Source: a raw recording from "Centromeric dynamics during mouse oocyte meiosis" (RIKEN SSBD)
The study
A collection of confocal time-lapses of mouse oocytes in meiosis, concerned with the SUMO pathway, PIAS ligases, Sgo2, PP2A and cohesion at centromeres.

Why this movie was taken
It is one of several recordings of oocytes expressing mEGFP-PIAS1, a tagged SUMO ligase; companion movies show its dominant-negative C350S form. Nobody chose this recording for what it shows. Left panel: fluorescence, a maximum projection of 10 planes 2.7 µm apart, with mEGFP-PIAS1 in green and H2B-mCherry (chromosomes) in magenta. Right panel: transmitted light, middle plane only. Field 30 µm, 0.094 µm per pixel. There are 105 frames about 9.46 min apart, from 0 to 983.4 min; the meiotic stage at the start is not recorded, and no treatment is mentioned. Seven frames are missing and black. Whole-field jumps are probably the microscope re-centring on the chromosomes. Images are smoothed (gamma 0.8) with one fixed contrast per channel, so a weak channel can show mostly background; bleaching is uncorrected. Projection hides depth, and short events can fall between frames.

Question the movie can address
Where is the PIAS1 signal relative to the chromosomes, and how do both change, if at all, over the recording?

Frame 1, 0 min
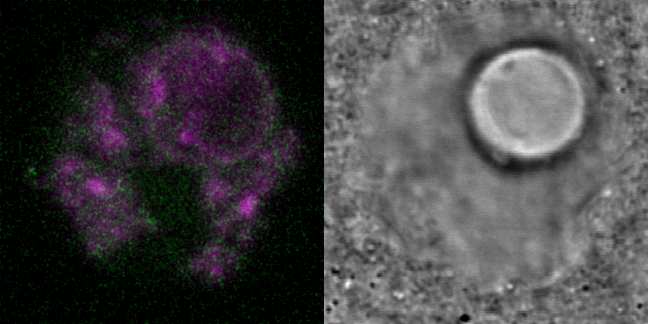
This is a fully grown or nearly grown mouse oocyte, still arrested in prophase I. Its intact germinal vesicle, roughly 22 µm across, forms a smooth area in transmitted light that excludes the granular cytoplasm, and it holds one large, round nucleolus about 10 µm wide. The homologues should be paired as bivalents, joined by crossovers and held by cohesin. In other work, falling cAMP activates CDK1, the envelope breaks down, the chromosomes condense and a spindle forms; separase then cuts arm cohesin at anaphase I, while Sgo2-PP2A protects centromeric cohesin until meiosis II. PIAS ligases attach SUMO to chromatin and centromere proteins, so this recording asks where mEGFP-PIAS1 lies as the chromosomes change.

H2B-mCherry shows decondensed chromatin, with no separate bivalents. It spreads through the nucleus in diffuse patches and encircles the nucleolus in a thin, incomplete shell, so chromatin is only partly gathered there, perhaps an intermediate between the NSN and SN configurations. The brightest foci are probably chromocentres, where pericentromeric heterochromatin clusters.

mEGFP-PIAS1 is dim but clearly nuclear and chromatin-associated. It is several times stronger over chromatin than in the cytoplasm, and about twice as strong over H2B-rich patches as over H2B-poor parts of the nucleus. It follows the chromatin clumps and the shell around the nucleolus, whose interior is dimmer. This fits a SUMO ligase held in the nucleus on chromatin, and resembles SUMO-2/3 itself, which is mainly nuclear at this stage in other mouse oocytes (PMC11496499). No centromere-sized foci stand out; the probable chromocentres are only slightly brighter than other chromatin.

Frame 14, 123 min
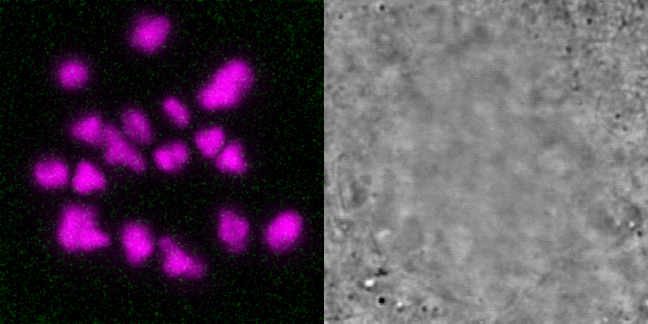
The oocyte has resumed meiosis and reached early prometaphase I. The germinal vesicle still had its outline and its 10 µm nucleolus at 47 min, but by 57 min the envelope outline had gone, the nucleolus had shrunk to a remnant about 3 µm wide and the chromatin had condensed into tangled threads. This collapse within one frame interval fits a switch-like rise in CDK1 activity, which disperses lamins and nucleolar proteins and drives condensin-dependent compaction.

By 85 min compact chromosomes had separated, and they then spread over about 25 µm. I count about 17 bodies now; larger ones probably overlap, so this fits 20 bivalents. They form no plate, and the outward movement is probably driven by early microtubules, which are unlabelled. Compaction concentrates H2B-mCherry, explaining much of its brightening.

mEGFP-PIAS1 stayed on chromatin until 38 min, dropped by about 40% at 47 min while the envelope was still outlined and H2B-mCherry had not fallen, and was almost gone by 57 min. The nucleus had probably begun to leak before its outline vanished, and its contents then diluted into an oocyte of far larger volume; release from chromatin or degradation could add to the loss. From about 76 min the cytoplasmic signal creeps up again, so new mEGFP-PIAS1 is probably being made. No centromeric foci appear.

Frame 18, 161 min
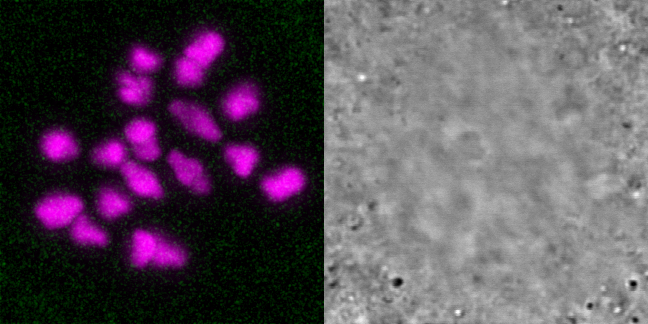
The bivalents are still in prometaphase I, shuffling individually without congressing. They change neighbours from frame to frame: a chain of central ones crowds together by 151 min and has loosened again by 161 min. The set still spans about 25 µm at its widest, with about 16 to 19 bodies distinguishable, consistent with 20 bivalents where some overlap in projection. Independent movement suggests changing microtubule contacts, whereas stage re-centring would shift them all together. In other work, mouse oocytes lack centrioles and build the spindle slowly from many microtubule-organising centres (PMC4501430), with stable kinetochore attachments coming later, so prolonged disorder here is expected.

Several elongated bivalents in the middle now lie roughly parallel. This could be early stretching along a developing spindle axis, but chance orientation is possible, and neither spindle nor kinetochores are labelled.

The mEGFP-PIAS1 signal is very low but rising steadily through the cytoplasm, as continued synthesis would produce. It is slightly stronger over the bivalents than between them; at this level bleed-through from H2B-mCherry could explain part of that. No foci mark arms or centromeres.

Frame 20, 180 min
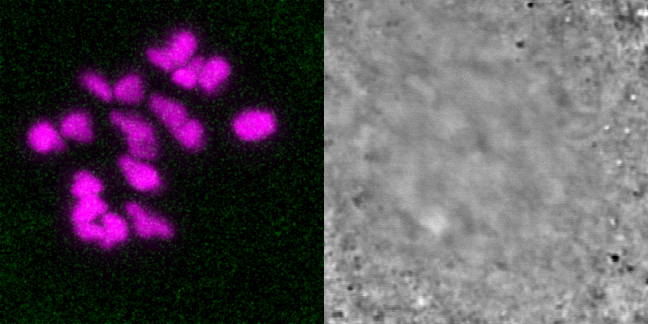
The oocyte remains in prometaphase I, but its bivalents are beginning to gather along one direction. The set narrows only slightly at its widest, from about 25 to 23 µm, yet along the tilt shared by the elongated bivalents it shrinks from about 20 to 16–17 µm. This would fit an early move toward a spindle equator, although rotation in depth could contribute. Within the set, four or so crowd together at one edge and several more cluster near the opposite edge, while one stays isolated at the side, so there is no plate. I distinguish roughly 18 or 19 bodies, still compatible with 20 overlapping bivalents.

Several central bivalents keep their long axes roughly parallel across the interval even as their neighbours change. This modestly strengthens the earlier idea of alignment along a developing spindle axis, where microtubules probably pull or push on paired homologues still linked by cohesin. Stable bi-orientation cannot be inferred without kinetochore or spindle labels.

mEGFP-PIAS1 keeps rising faintly in the cytoplasm and remains slightly stronger over the bivalents, without foci on arms or at likely centromere ends.

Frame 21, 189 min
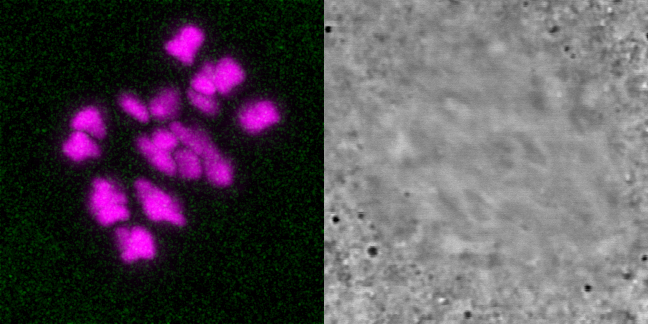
The bivalents are still in prometaphase I and still exchanging neighbours, with a looser group now forming in the middle of the set. Four or five overlap there, while the crowded cluster at one edge has opened into two or three bodies. The pair on one side has moved inward by roughly 3 µm, but the isolated bivalent opposite has barely shifted. That difference argues against stage movement and fits individual microtubule pushing and pulling, although rotation in depth could contribute. The set still spans about 22 µm, but its width along the shared tilt has eased to about 15 µm, so gathering continues without a plate.

Several elongated bivalents keep a shared tilt, and transmitted light now shows faint streaks with a similar slant in the organelle-poor zone around them. These could be spindle fibres, which would support a developing axis, but some coincide with chromosomes and may be their outlines.

mEGFP-PIAS1 is a weak, still-rising cytoplasmic haze, about a quarter to a third stronger over the bivalents. It covers them evenly, with no foci at likely centromere ends.

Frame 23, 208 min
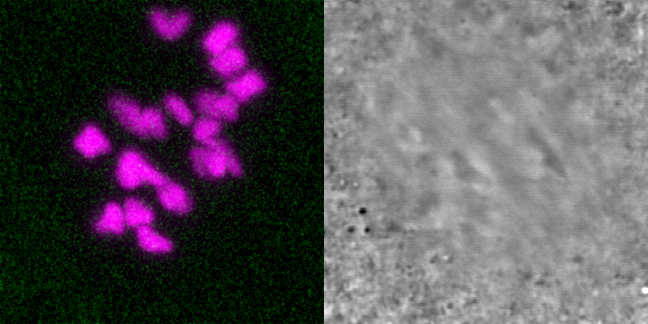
The oocyte remains in prometaphase I, but its bivalents now show more common orientation. The crowded central group has come apart: by 199 min one elongated bivalent had separated from the rest, and by 208 min a gap divides the bodies on its two sides. Three others form a chain along one edge, beside one outlying bivalent.

The set is becoming a loose, broken band, about 23 µm long, lying roughly across the shared tilt of the elongated bivalents. This could be an early version of the prometaphase belt described in other mouse oocytes, where bivalents congress over the spindle surface toward the rim of the future equator (PMC12457643). However, the outlying bivalent keeps the set about 16–18 µm wide along the presumed spindle axis, no narrower than at 189 min, so this is not congression. The thin bridge between two bodies probably reflects overlapping bivalents, as three lay in line there earlier.

The strongest transmitted-light streaks coincide with tilted bivalents, weakening their earlier reading as possible spindle fibres. mEGFP-PIAS1 continues to rise in the cytoplasm and lies slightly stronger over whole bivalents, without foci.

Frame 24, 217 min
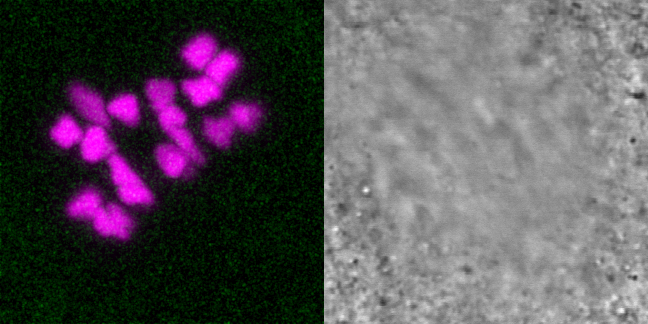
The oocyte is still in prometaphase I, but its bivalents now form a slightly more compact, oriented band. The outlying bivalent is no longer apart from the set; it has probably joined the group of three at that end, although identities are uncertain across 9.5 min. Along the shared tilt, the set narrows from about 18 to 14 µm, mostly because that outlier is gone, while the band stays about 21 µm long. This modestly supports a prometaphase belt but is not yet congression. The common shift of the bivalents at the opposite end could be re-centring.

Several central bodies line up in a file along the tilt. A neighbouring one, tapered and about 5 µm long, may be a bivalent stretched by microtubules pulling on cohesin-linked homologues. The earlier bridge may therefore have been part of one stretched bivalent, although overlap remains possible. Transmitted light shows no definite spindle.

mEGFP-PIAS1 remains mostly cytoplasmic, with a weak, even excess over the bivalents that has grown with the cytoplasmic pool while H2B-mCherry stayed level. A loose association with whole chromosomes is therefore more likely than bleed-through alone; no foci appear.

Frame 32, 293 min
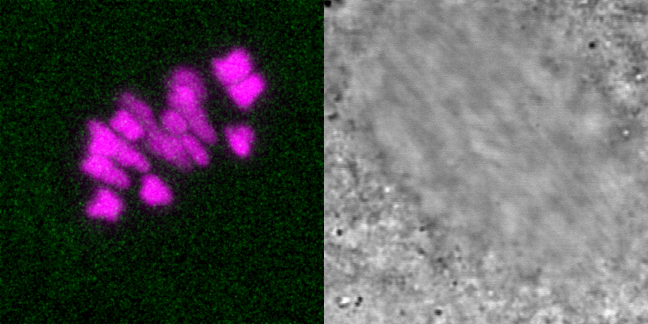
The oocyte has reached late prometaphase I: its bivalents are congressing on a visible bipolar spindle. At 246 and 255 min two or three groups still lay off to one side of the set, but by 284 min they had largely merged into a band about 9–10 µm deep along the shared tilt, down from about 14 µm, and still over 20 µm long. The depth fell most between 255 and 284 min. By 293 min two bivalents sit off the band toward the same pole, so this is not yet a stable metaphase plate.

Many bivalents are now elongated to about 5 µm and parallel, as expected if opposing kinetochore pulls stretch homologues held by cohesin and crossovers. Fine streaks along this tilt now fill the organelle-poor zone well beyond the chromosomes. They are probably spindle fibres, so my earlier doubt about a visible spindle no longer holds.

mEGFP-PIAS1 has risen several-fold in the cytoplasm since 123 min and stays roughly a quarter stronger over the bivalents. The excess follows their bodies, with no foci at the pole-facing ends where centromeres should lie.

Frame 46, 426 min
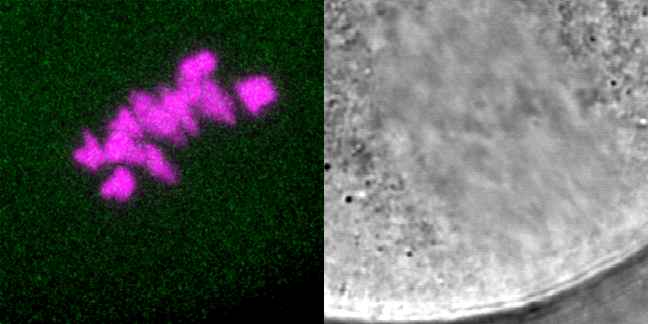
The oocyte is in late prometaphase or early metaphase I, and its spindle is probably beginning to migrate. The bivalents keep crossing and rejoining the band: groups stick out toward either pole at 340 and 378 min, the band is tightest at 407 min (about 19 µm by 8–9 µm), and some lie off it again at 426 min. This fits continuing correction of kinetochore attachments, with no homologue separation.

The cortex first enters at about 359 min, beyond one spindle end, and now lies roughly 16–17 µm from the chromosomes, compared with about 19 µm at 397 min. Re-centring alone would not shorten that distance, though rotation could contribute. In other mouse oocytes, actin drives this migration, making a small polar body possible.

The mEGFP haze continues its steady rise and stops at the oocyte edge, so it is cytoplasmic. Because it was almost absent just after breakdown, accumulating mEGFP-PIAS1 explains it better than constant autofluorescence. By 407–426 min the band itself stands out faintly, about a third stronger than its surroundings, so PIAS1 associates weakly with the bivalents as a whole, without foci.

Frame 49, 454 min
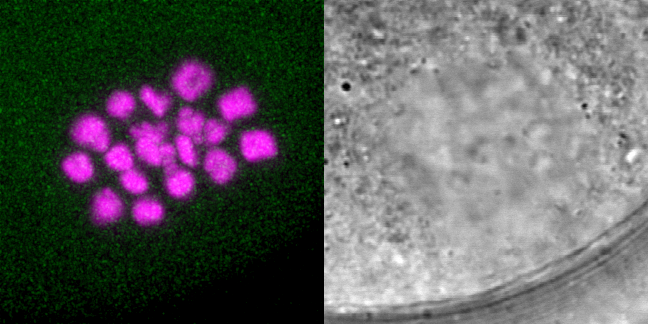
The metaphase-like spindle has probably turned its axis toward the viewer, so the bivalents now lie in a disc seen nearly end-on rather than a band seen from the side. The set keeps its length of about 20 µm while its depth grows from about 9 to 13 µm, mostly after 435 min. Elongated bivalents become rounded, well-spaced bodies, and the fibre-like streaks give way to mottling. True scattering would not explain this combination well. I distinguish about 18 bodies, consistent with 20 bivalents; one with a dim centre may be a ring bivalent viewed down its axis.

Either the spindle rotated or the whole oocyte rolled. The cortex now lies about 13 µm from the set's centre, but because a pole probably no longer faces it, my earlier evidence for migration is weaker.

mEGFP-PIAS1 now shows faint, bivalent-shaped patches roughly a third stronger than the cytoplasm between them, as a loose association with whole bivalents would. Centromere ends would now project onto the arms, so this view cannot separate them.

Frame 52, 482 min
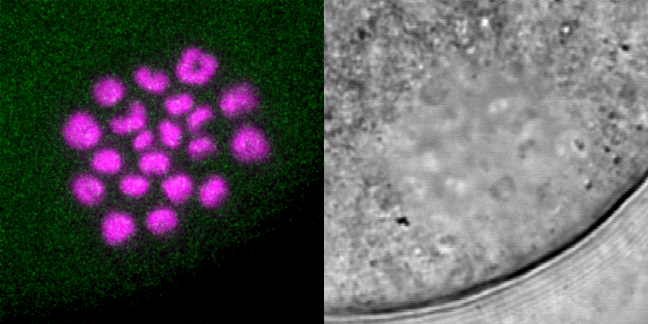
The oocyte holds its bivalents in a metaphase I-like plate, now seen almost straight down the spindle axis. The set has filled out from about 20 by 13 µm to about 20 by 15 µm, and the central bivalents that overlapped at 454 min have opened into separate bodies. I now count 20, the full set expected in mouse with homologues still paired. At least one is an open ring, as expected for homologues joined by crossovers near both ends.

From 463 min the bivalents largely keep their neighbours, so this probably reflects the last of the tilt plus slight respacing on balanced kinetochore fibres, rather than renewed shuffling. Smaller bodies fill the middle and larger ones lie mostly around the rim, so the set is a filled disc, not a hollow prometaphase belt.

The cortex is about 11 µm from the disc's centre, only 1–2 µm closer than at 454 min, which migration or rolling could produce. mEGFP-PIAS1 is weakly stronger over each bivalent than in the gaps, but neither the ring nor any chromosome end carries a distinct focus.

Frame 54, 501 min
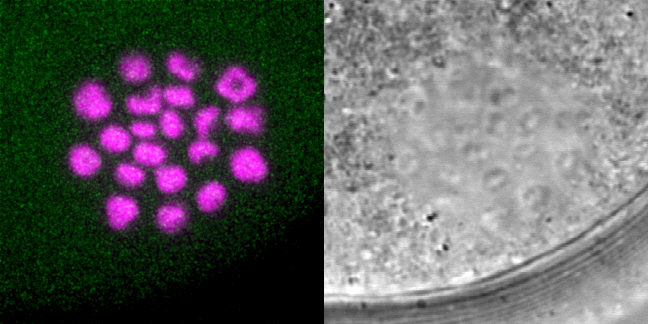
The metaphase I-like plate is turning as a unit about the axis pointing toward the viewer, with its bivalents still held in a stable pattern. All 20 can be followed by their neighbours. Most rim bivalents, including the open ring, advance clockwise by roughly 10–20° or a little more, while two at the cortex-facing edge hardly advance and move slightly apart. Balanced kinetochore fibres would produce this combination of collective turning and small individual slips. The nearby cortex seems to turn less, so the spindle may be rotating within the oocyte, though a changed transmitted-light focus leaves whole-oocyte rolling possible.

The disc stays about 19 µm across at its widest, and no homologues have visibly separated, so arm cohesin is probably intact. A faint strand now joins two inner bivalents, likely where their ends overlap in projection. The plate centre remains about 11 µm from the cortex, with no clear migration.

mEGFP-PIAS1 is now visible as patches matching individual bivalents, roughly 30–40% stronger than the cytoplasm between them. The patches cover whole bivalents rather than marking one end.

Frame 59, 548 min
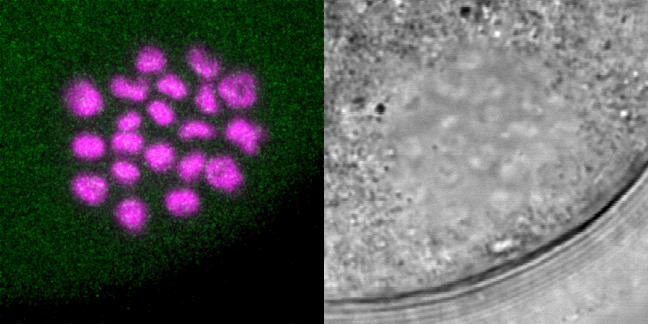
The metaphase I-like plate has stopped turning as a unit and is exchanging bivalents between its interior and rim. One inner bivalent moves about 2 µm outward, mostly between 511 and 520 min, into a rim gap that widens from about 6 to 8–9 µm. Nearer the cortex, a rim bivalent sinks inward more gradually by about 2.5 µm, and its former rim neighbours close from about 9 to 5 µm. Rim bodies on opposite sides now move in opposing senses, so this is not simple rotation. Probably bivalents stay near the equator while their kinetochore fibres slide sideways and repack, although tilt could contribute.

All 20 bivalents remain, the disc stays about 19 µm wide, and no homologues have separated. Roughly eight hours after breakdown, separase has evidently not triggered anaphase I; whether the spindle checkpoint is still active cannot be seen. The cortex remains 11–12 µm away, without evident spindle migration. mEGFP-PIAS1 on the bivalents is strengthening, to about 40% above the surrounding cytoplasm, while H2B-mCherry stays level. The signal still covers whole bivalents, with no centromere-sized foci.

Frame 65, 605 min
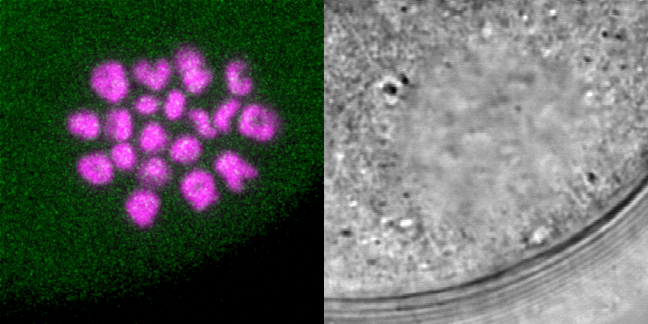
The metaphase I-like plate has resumed turning about the axis pointing toward the viewer while still repacking its bivalents, so the standstill I described by 548 min was only a pause. Most rim bivalents, including the open ring, advance clockwise by about 15–30°, but the outermost one near the cortex barely advances. Its former rim neighbour moves inward by about 3 µm, mostly from 577 to 596 min. Opposite, an inner bivalent shifts outward until it overlaps a rim one. Torque from the spindle or surrounding cytoplasm is probably turning the plate, with kinetochore fibres sliding past each other; oocyte rolling remains possible.

Several bivalents crowd together at 596 min and partly separate by 605 min, perhaps through a slight tilt. All 20 can still be accounted for, and no homologues have separated, so anaphase I has not begun about nine hours after breakdown. The cortex stays roughly 12 µm away, without evident migration. mEGFP-PIAS1 is clearly accumulating on the bivalents, now about 50% above the cytoplasm between them, and has a grainy texture within some. H2B-mCherry has not brightened to match, so this is recruitment of PIAS1, though no strong centromere-sized focus stands out.

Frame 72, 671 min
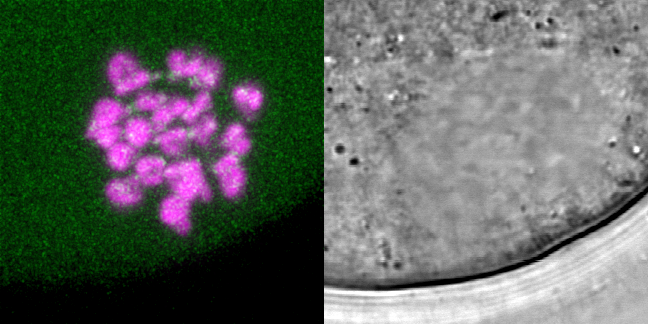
MEGFP-PIAS1 on the bivalents is sharpening from an even coating into foci. A small focus at the edge of one rim bivalent stands out at 643 min. By 662–671 min many patches lie at bivalent margins, with faint strands in the gaps between them, and the signal over bivalents is about 70% above the cytoplasm. H2B-mCherry stays level and cytoplasmic mEGFP-PIAS1 rises only slightly, so PIAS1 is being concentrated locally. Without a kinetochore marker, centromeres cannot be told from arms or from spindle-associated material. In other mouse oocytes SUMO-2/3 gathers on chromatin after breakdown (PMC11496499), so its substrates could help recruit the ligase.

The metaphase I plate repacks rather than turning as a whole: the open ring slides about 4 µm along the rim toward the cortex between 615 and 643 min, while bivalents on the opposite side hardly advance. The plate then crowds, its width falling from about 20 to 18 µm, and several bodies merge or look doubled. Tilt of the spindle fits this best, because no two homologue masses move apart; separation along the viewing axis could be hidden by projection. The cortex remains about 11 µm away, and no polar body has appeared.

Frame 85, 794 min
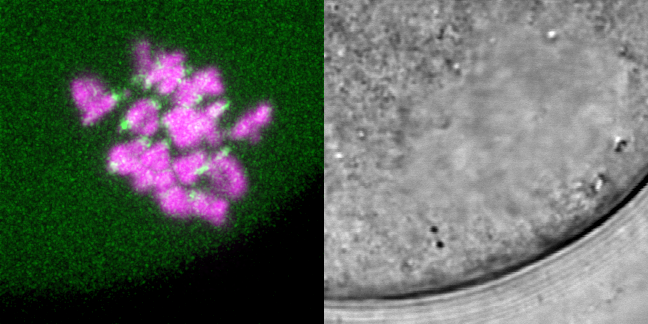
MEGFP-PIAS1 now forms clear foci beside the bivalents, while the oocyte remains apparently delayed in metaphase I about 12 hours after breakdown. Strong foci multiply between 681 and 709 min, are most numerous around 738–756 min (roughly 30), and are fewer by 794 min (about 20), although overlap or depth may hide some. The cytoplasmic signal rises only about 10% while the foci form, so they reflect local concentration rather than a general brightening. Several cap the ends of elongated bivalents, which would fit centromeric recruitment, but others lie in the gaps. Stretched pericentromeres, kinetochores or spindle-associated protein could all produce this, as could aggregation of tagged PIAS1.

The set reopened to about 19 µm by 690 min, and ring-shaped bivalents are clear at 738 min, so PIAS1 gathers while homologues are still joined. The plate turns back counterclockwise by about 30° between 709 and 756 min. After 756 min bivalents crowd and overlap, with two outliers at opposite sides, probably through spindle tilt or loosening alignment. No homologue masses have separated, no polar body is visible, and the cortex stays roughly 11 µm away.

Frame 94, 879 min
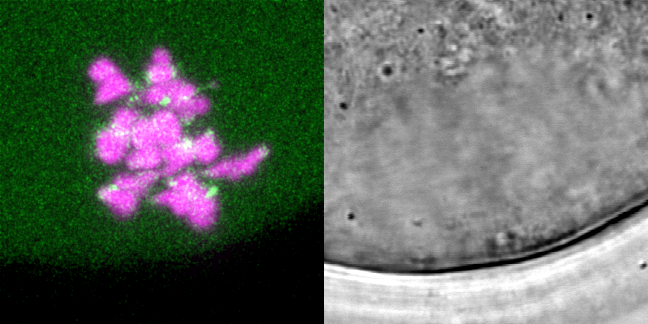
The metaphase I spindle has probably tilted back toward a side view. By 832–851 min the bivalents stack in rows about 17 µm long, many elongated sideways, within an organelle-poor zone now drawn out roughly parallel to the cortex. This favours tilt for the earlier crowding. The set and its outliers turn clockwise by about 10°, mostly by 832 min; the cortical outline turns somewhat too, so the oocyte itself may have rolled.

The tapered outlier and the V-shaped one lie off opposite sides, with pointed ends facing the set, suggesting uneven pulling or incomplete alignment. No two homologue masses separate and no polar body appears, so anaphase I is still not evident nearly 14 hours after breakdown.

mEGFP-PIAS1 persists as patches at several chromosome tips, modestly strengthening a centromeric location. From 813 to 842 min the V-shaped body carries foci at its set-facing and outer tips, with a beaded strand leading from it toward the set at 813 min. The tapered one shows a focus at its set-facing end by 842 min and another at its outer tip by 879 min. Foci at both ends are what a bivalent with opposed centromeres would show, and a strand could be stretched pericentromere. Overall, though, foci crowd one pole-facing side only at 851–870 min, so spindle-associated protein or aggregates remain possible.

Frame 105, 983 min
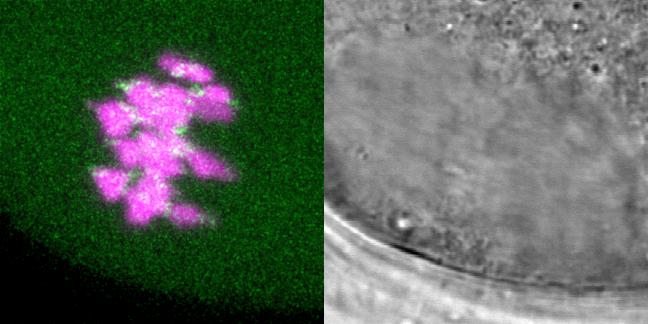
The oocyte ends the recording still in metaphase I, about 15.5 hours after germinal vesicle breakdown, with no homologue separation or visible polar body. The V-shaped outlier merges with the set and the tapered one draws partly inward by 964 min, leaving a side-on band about 18 by 12 µm. At 983 min it is looser, about 14 µm wide, with bivalents protruding toward both poles. This fits continuing attachment correction or slight tilt. A persistent spindle checkpoint, tagged PIAS1 or light damage could explain the delay; none is tested here.

The cortex and bivalent axes turn clockwise together, favouring whole-oocyte rolling. The spindle still lies roughly parallel to the cortex, about 11–13 µm from the plate centre.

mEGFP-PIAS1 stays about twice as strong over the chromosomes as in the cytoplasm, whose level no longer rises. Foci mark some chromosome tips and margins on both sides at 898–927 min, but across the whole band they are not clearly more frequent at the pole-facing edges than chromatin itself, so the pattern does not by itself show centromeric recruitment. A bright, split focus also sits beside the chromatin at 898–917 min before disappearing, and others occupy clefts, so pericentromere, kinetochore or spindle-associated protein and aggregates all remain possible.

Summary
The oocyte left prophase I arrest and built a spindle that aligned its bivalents, but it did not divide. Its germinal vesicle was intact at 47 min and gone by 57 min; chromatin condensed, and bivalents were separate by 85 min. They shuffled without a plate through about 217 min, though the set was already narrowing along one axis from 161 to 189 min, then congressed between 255 and 293 min on probable spindle fibres seen in transmitted light. This fits slow, acentrosomal spindle assembly known from other mouse oocytes (PMC4501430).

Bivalents kept leaving and rejoining the band until about 426 min. The plate then probably tilted toward the viewer, showing 20 bivalents at 482 min, some ring-shaped, as expected for homologues joined by crossovers and arm cohesin. It turned and repacked its bivalents through about 756 min and later returned to a side view. At 983 min, about 15.5 hours after breakdown, no homologue separation or polar body was visible, so separase had probably not cleaved arm cohesin.

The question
The movie answers this in good part. mEGFP-PIAS1 lies on prophase chromatin (0–38 min), falls by about 40% at 47 min and is almost lost by 57 min as the nucleus opens. It then rises steadily in the cytoplasm from about 76 min to a plateau near 750 min. Through prometaphase and early metaphase I it is about 20–40% stronger over whole bivalents; part of the earliest, weakest excess could be bleed-through, but the excess grows while H2B-mCherry stays level, and a companion C350S recording lacks it. The coating strengthens to about 1.5-fold by 596 min and twofold by 738 min. Foci emerge at 643–671 min, peak at 738–756 min and persist to 983 min. Foci at both ends of two outlying bivalents (813–879 min) support centromeric or pericentromeric recruitment. Across the whole band, however, foci are not consistently enriched at pole-facing edges, and some lie in clefts. Without a centromere marker, and with depth projected away, the site is unresolved. The chromosomes change from diffuse chromatin to aligned, unseparated bivalents.

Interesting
1. The foci appear abruptly, about 10 hours after breakdown, while cytoplasmic mEGFP-PIAS1 rises only about 10%. They need no anaphase: another undivided oocyte (L1) forms them at about 490–510 min, whereas two that divided (L4, L17) show them after separation. A concentration threshold or a timed change in substrates would fit; confidence is moderate. In L1, PIAS1 threads stretch many micrometres from bivalents toward the poles, which favours pericentromeric or kinetochore material over random aggregates. Varying dose and staining endogenous PIAS1 with a centromere marker would test this.

2. Metaphase I is prolonged here. Two companion oocytes expressing the same construct divided, so mEGFP-PIAS1 alone does not always block anaphase; a higher dose, an active checkpoint, light damage or poor oocyte quality could contribute. The lack of visible separation is fairly certain; the cause is unknown. Compare uninjected, unimaged and C350S-expressing oocytes, measure securin loss, and inhibit Mps1.

3. Smaller bivalents tend to occupy the plate's interior and larger ones its rim (482–492 min, about 20% less projected area inside), while neighbours still exchange (511–605 min). Chromosome size may bias position through drag or crowding in the spindle. Confidence is low to moderate for the pattern, which weakens where bodies overlap, and low for the mechanism. Chromosome-specific labels, three-dimensional tracking and many oocytes would test it.

